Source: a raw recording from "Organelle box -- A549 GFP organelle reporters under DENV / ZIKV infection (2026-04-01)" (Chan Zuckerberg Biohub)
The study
Live human lung adenocarcinoma A549 cells, each well carrying one GFP-tagged organelle marker (SEC61B, TOMM20, EEA1 or CLTA), were imaged in 3D every 6 h on a spinning-disk confocal, either uninfected or after Dengue or Zika virus was added. The collection allows organelles and cell state to be compared between conditions over time.

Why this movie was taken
It is one of 17 EEA1 fields from the Dengue wells (C3, C4); this one is from well C4. Left panel: GFP-tagged EEA1, a marker for early endosomes, shown as the archive's maximum projection, which may not span the whole cell depth (gamma 0.7, fixed contrast; the brightest parts may saturate). Right panel: label-free phase of the same field, one plane, reconstructed from brightfield. Scale 0.352 µm per pixel. There are only 4 frames, at 0, 6, 12 and 18 h after the first; filming began a few hours after virus addition, exact delay and dose not given. No channel reports which cells are infected. Cells can move, divide or detach unseen between frames, and bleaching, drift and focus are uncorrected. The field was not chosen for what it shows and may be uneventful.

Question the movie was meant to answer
Do the distribution, number or brightness of EEA1-marked structures, or the cells' shape and density, change over 18 h in a Dengue-exposed well, and would any change differ from uninfected or Zika wells?

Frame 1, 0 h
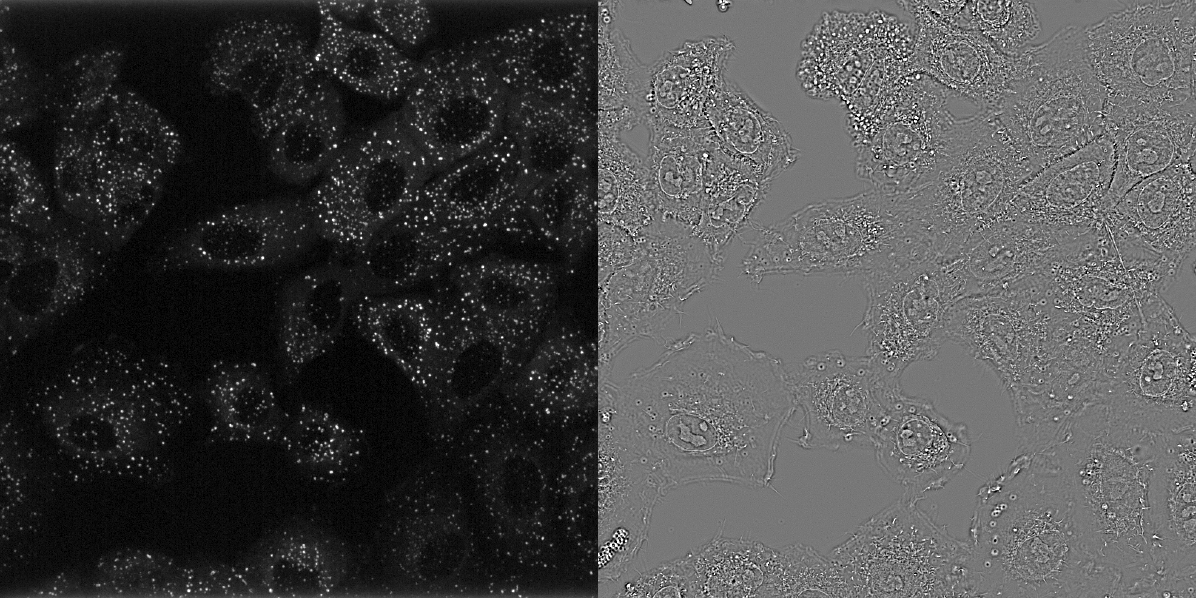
These A549 lung epithelial cells are running steady endocytic traffic, with EEA1 marking its first sorting station. EEA1 is a long coiled-coil tether that cycles between cytosol and membrane. It binds early endosomes by recognising Rab5-GTP together with the lipid PI3P, then captures incoming vesicles for fusion; cargo is recycled or passed on toward late endosomes and lysosomes. In other work, Dengue virus usually enters by clathrin-mediated uptake and passes through this compartment before acid-triggered fusion, often in late endosomes. Filming began hours after virus addition, so the series mostly probes what follows entry, such as replication and stress, rather than the first uptake.

At this point the endosome population looks ordinary: each cell holds many small, separate EEA1 puncta spread through the cytoplasm, some denser beside the nucleus, over a faint haze that is probably unbound cytosolic EEA1. Nuclei exclude the haze, and the few puncta over them probably lie above or below in the projection. Brightness and number vary between neighbours, which could reflect marker expression, cell thickness or endocytic activity. Most cells are well spread in islands with open gaps and have clear nucleoli; one near the top is packed with granules, possibly stressed. Nothing here identifies infected cells.

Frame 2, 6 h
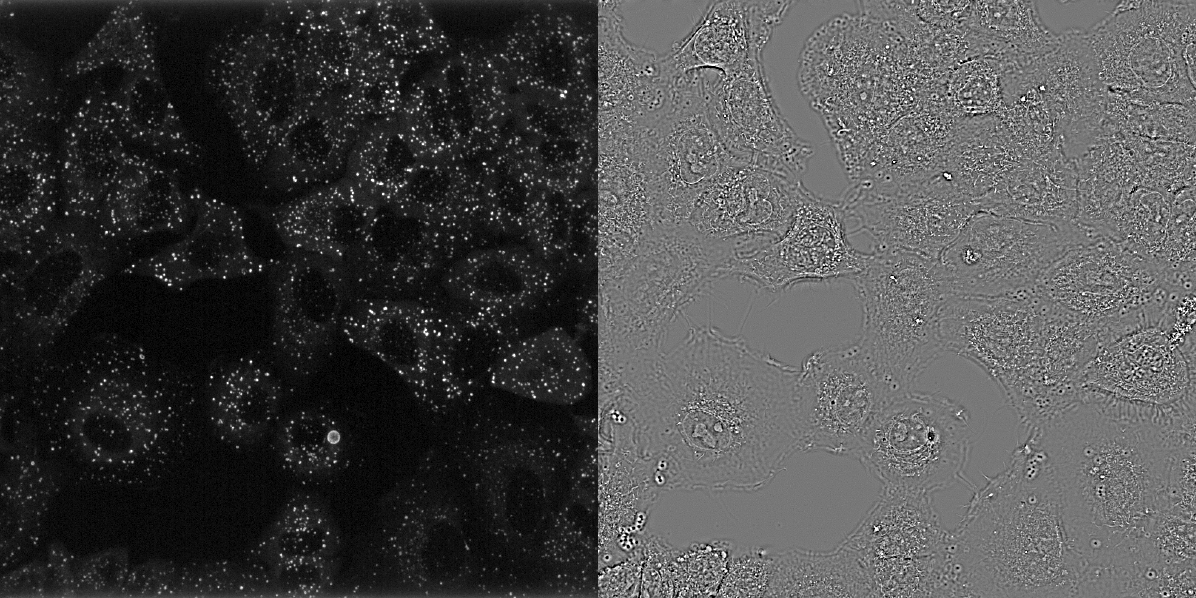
The cells keep dividing, migrating and spreading while their early-endosome network stays largely intact. A cell at the right-hand edge of the field appears to be in mitosis. At 0 h a cell there had a clear nucleus with nucleoli that excluded EEA1 haze; now the haze fills the whole cell, the nuclear outline and nucleoli are gone, and the margin has drawn in. This fits nuclear envelope breakdown letting cytosolic EEA1 mix, while its endosomes persist as separate puncta. The elongated cell in the gap between islands is now compact and angular, anchored to neighbours on both sides, if it is the same cell. The granule-packed cell near the top is flatter and less granular, so any stress was probably reversible, or a neighbour has taken its place. Most cells keep scattered puncta, with no shared collapse toward the nucleus.

A small cell at the edge of the lower gap carries an EEA1-coated ring about 4 µm across, matching a dense round body in phase. This is probably a recently formed phagosome around debris, or a large macropinosome; in other work, such compartments recruit EEA1 through Rab5 and PI3P only briefly. A swollen endosome is also possible. A near-identical ring occurs in an uninfected well of this experiment, so it need not reflect Dengue.

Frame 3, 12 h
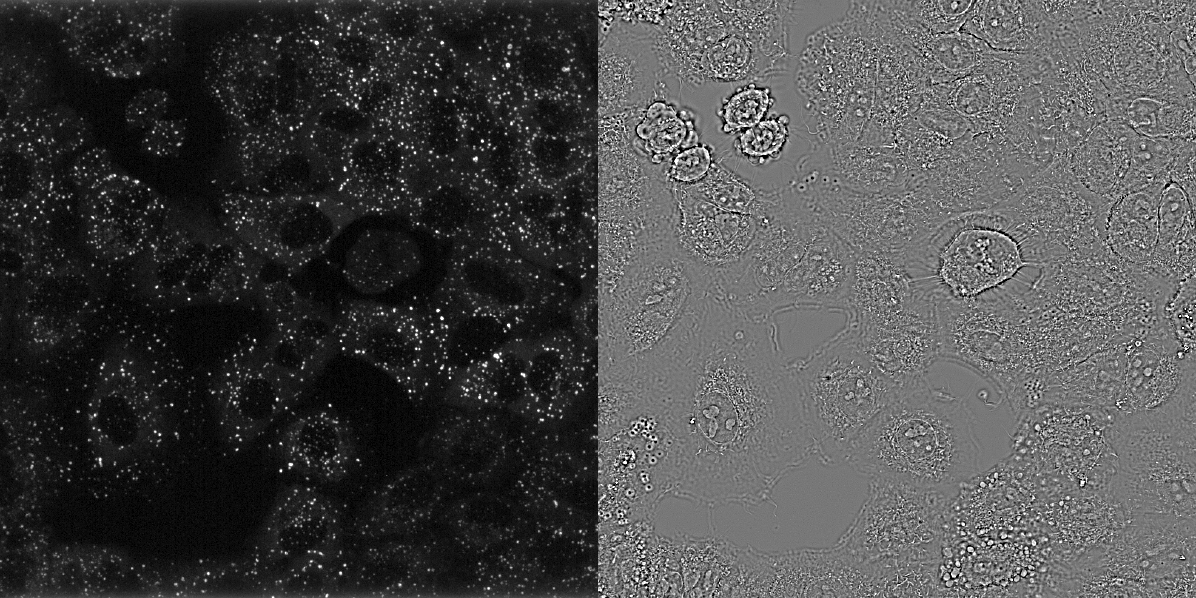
The monolayer is turning over cells while its endocytic network continues. One cell in the central island has rounded up on retraction fibres, and EEA1 haze spreads across most of it with no excluded nucleus, except for a narrow dim band at its middle that lines up with a dense bar in phase. That bar is probably condensed chromosomes at metaphase. Its puncta are faint, but the cell apparently there at 6 h was already dim, and rounding may lift endosomes out of the projection. Where the right-edge cell had lost its nuclear outline at 6 h, two abutting cells now each hold a haze-free nucleus, so it has probably divided.

In the upper gap, two small, abutting cells with EEA1 puncta sit near two similar rounded bodies, and all four are blebbing. They could be recently divided pairs, since cells often bleb at mitotic exit, or dying cells; EEA1 does not decide between these. Elsewhere, spreading cells have narrowed the middle gap. Lower-right cells have become packed with large granules or vacuoles without matching EEA1 rings, so these are probably not enlarged early endosomes.

The earlier EEA1-coated ring is gone, consistent with transient recruitment on a maturing phagosome or macropinosome. Most neighbours keep scattered puncta; nothing identifies a Dengue effect.

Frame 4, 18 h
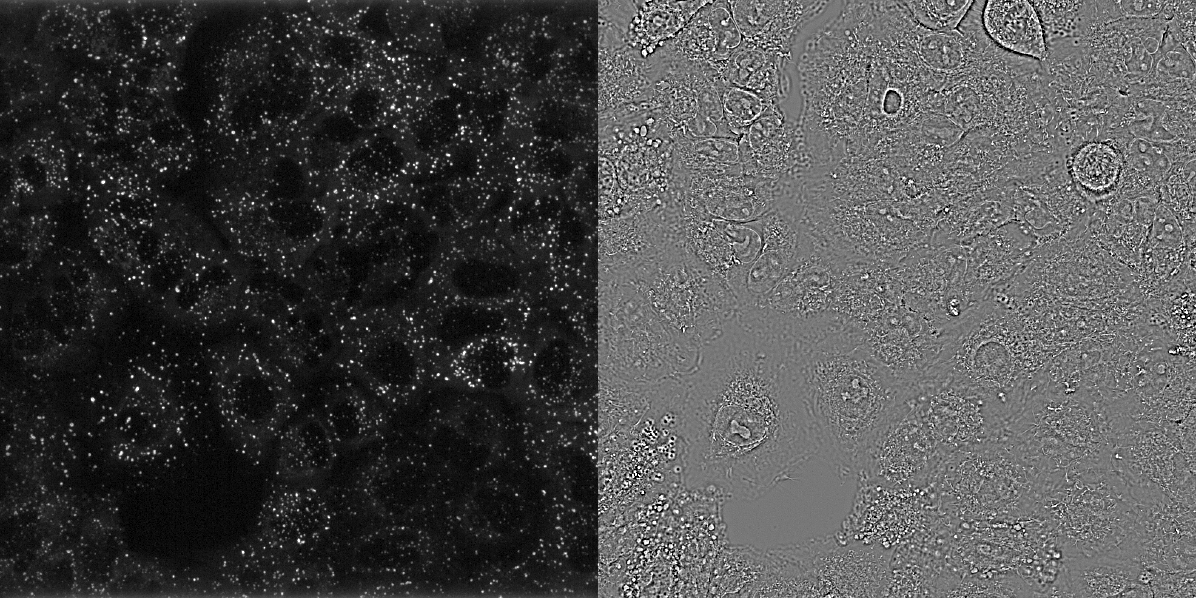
The rounded cell in the central island has flattened back into the monolayer, which favours the mitotic reading over lethal stress. Its position now holds spread, dim territory with fewer EEA1 puncta and dark nuclear areas, probably two daughters that inherited low marker expression, though the division itself fell between frames. All four blebbing bodies in the upper gap are gone, and flat cells with nuclei and puncta now fill much of it. This suggests that at least some were newly divided cells that spread, although others may have died and detached. Migration and spreading have closed the middle gaps and shrunk the lower one, while new cells have rounded at the upper right.

Granule packing has eased in the lower-right cells, though patches remain, and has become prominent at the lower left and upper left, again without EEA1 rings. Of the two probable sisters near the right edge, one now has bright endosomes gathered around its nucleus. Bright puncta already lay beside that nucleus at 12 h, so they have concentrated further, perhaps by cell compaction or dynein-driven transport, while its sister's have become dimmer. Most other cells keep scattered puncta. Over 18 h, early endosomes show no field-wide reorganisation, but without an infection readout a Dengue effect cannot be excluded.

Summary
EEA1 binds early endosomes through Rab5-GTP and PI3P and tethers incoming vesicles for fusion, so its puncta report the first sorting station of endocytosis. At 0 h, these A549 cells carried many small, separate puncta through the cytoplasm, over a faint, probably cytosolic haze. At 6 h, one cell held an EEA1-coated ring about 4 µm across around a dense body, probably a young phagosome or macropinosome; the ring was absent at 12 h. Also at 6 h, a right-edge cell had lost its nuclear outline and filled with EEA1 haze, and by 12 h two nucleated cells lay there, a probable division. At 12 h, a central-island cell had rounded on retraction fibres with a probable metaphase plate, and four blebbing bodies sat in and beside the upper gap. By 18 h, flat cells occupied both places, consistent with division and respreading, although no division was caught in the act and some blebbing cells may have died. Spreading, migration and probably proliferation closed most gaps. Granule packing appeared in different cells at different times without matching EEA1 rings. Most cells kept scattered endosomes throughout.

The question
The movie answers this partly. EEA1 distribution stays broadly punctate, without shared perinuclear collapse or general enlargement; the exceptions are the ring at 6 h and one cell whose endosomes gather around its nucleus by 18 h. Puncta number and brightness are steady: about 47, 48, 47 and 51 detected puncta per 1,000 µm² of cell area at 0, 6, 12 and 18 h, with median puncta intensity changing by only about 6%. More puncta in the field therefore mainly reflect more cell cover, which rises from about 79 to 97%. Two uninfected fields also gain cover (66 to 95% and 53 to 70%) with puncta density nearly steady (54 to 57 and 48 to 53), as does one Zika field (47 to 48). A crowded Zika field rises from 60 to 71, and a field from the other Dengue well falls from 42 to 36, so the two Dengue fields move in opposite directions and show no consistent Dengue effect. With so few fields, infected cells unmarked and early entry before filming, a small or cell-specific effect remains possible.

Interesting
1. The 6 h body recruits EEA1 around its whole rim. This suggests PI3P on a large uptake compartment, perhaps containing debris; moderately confident. An uninfected field shows a similar 4 µm ring around a dense body at 0 h, gone by 6 h, so this is probably ordinary A549 behaviour. Imaging every minute with a PI3P probe, LAMP1 and fluid dextran would separate phagosome, macropinosome and swollen endosome.

2. Granule-packed cells appear at the top at 0 h, lower right at 12 h and lower left and upper left at 18 h, and the first two lose much of this texture. The granules could be lipid droplets, lysosomes or vacuoles in a reversible state, or cells may have moved. Uninfected fields also contain granular cells, but strongly granular texture, which includes some rounded cells, rose about threefold here and stayed low in both; whether virus contributes is open. The lack of EEA1 rings is fairly clear. Lipid-droplet and lysosome dyes, cell tracking and Dengue antigen staining would test this.

3. At 18 h, a dense-rimmed oval body, roughly 6 by 9 µm, lies within the upper-central cell sheet without an obvious EEA1 ring. It could be a matured engulfment vacuole or material on top; low confidence. Z-stacks with membrane dye and LAMP1 would decide.

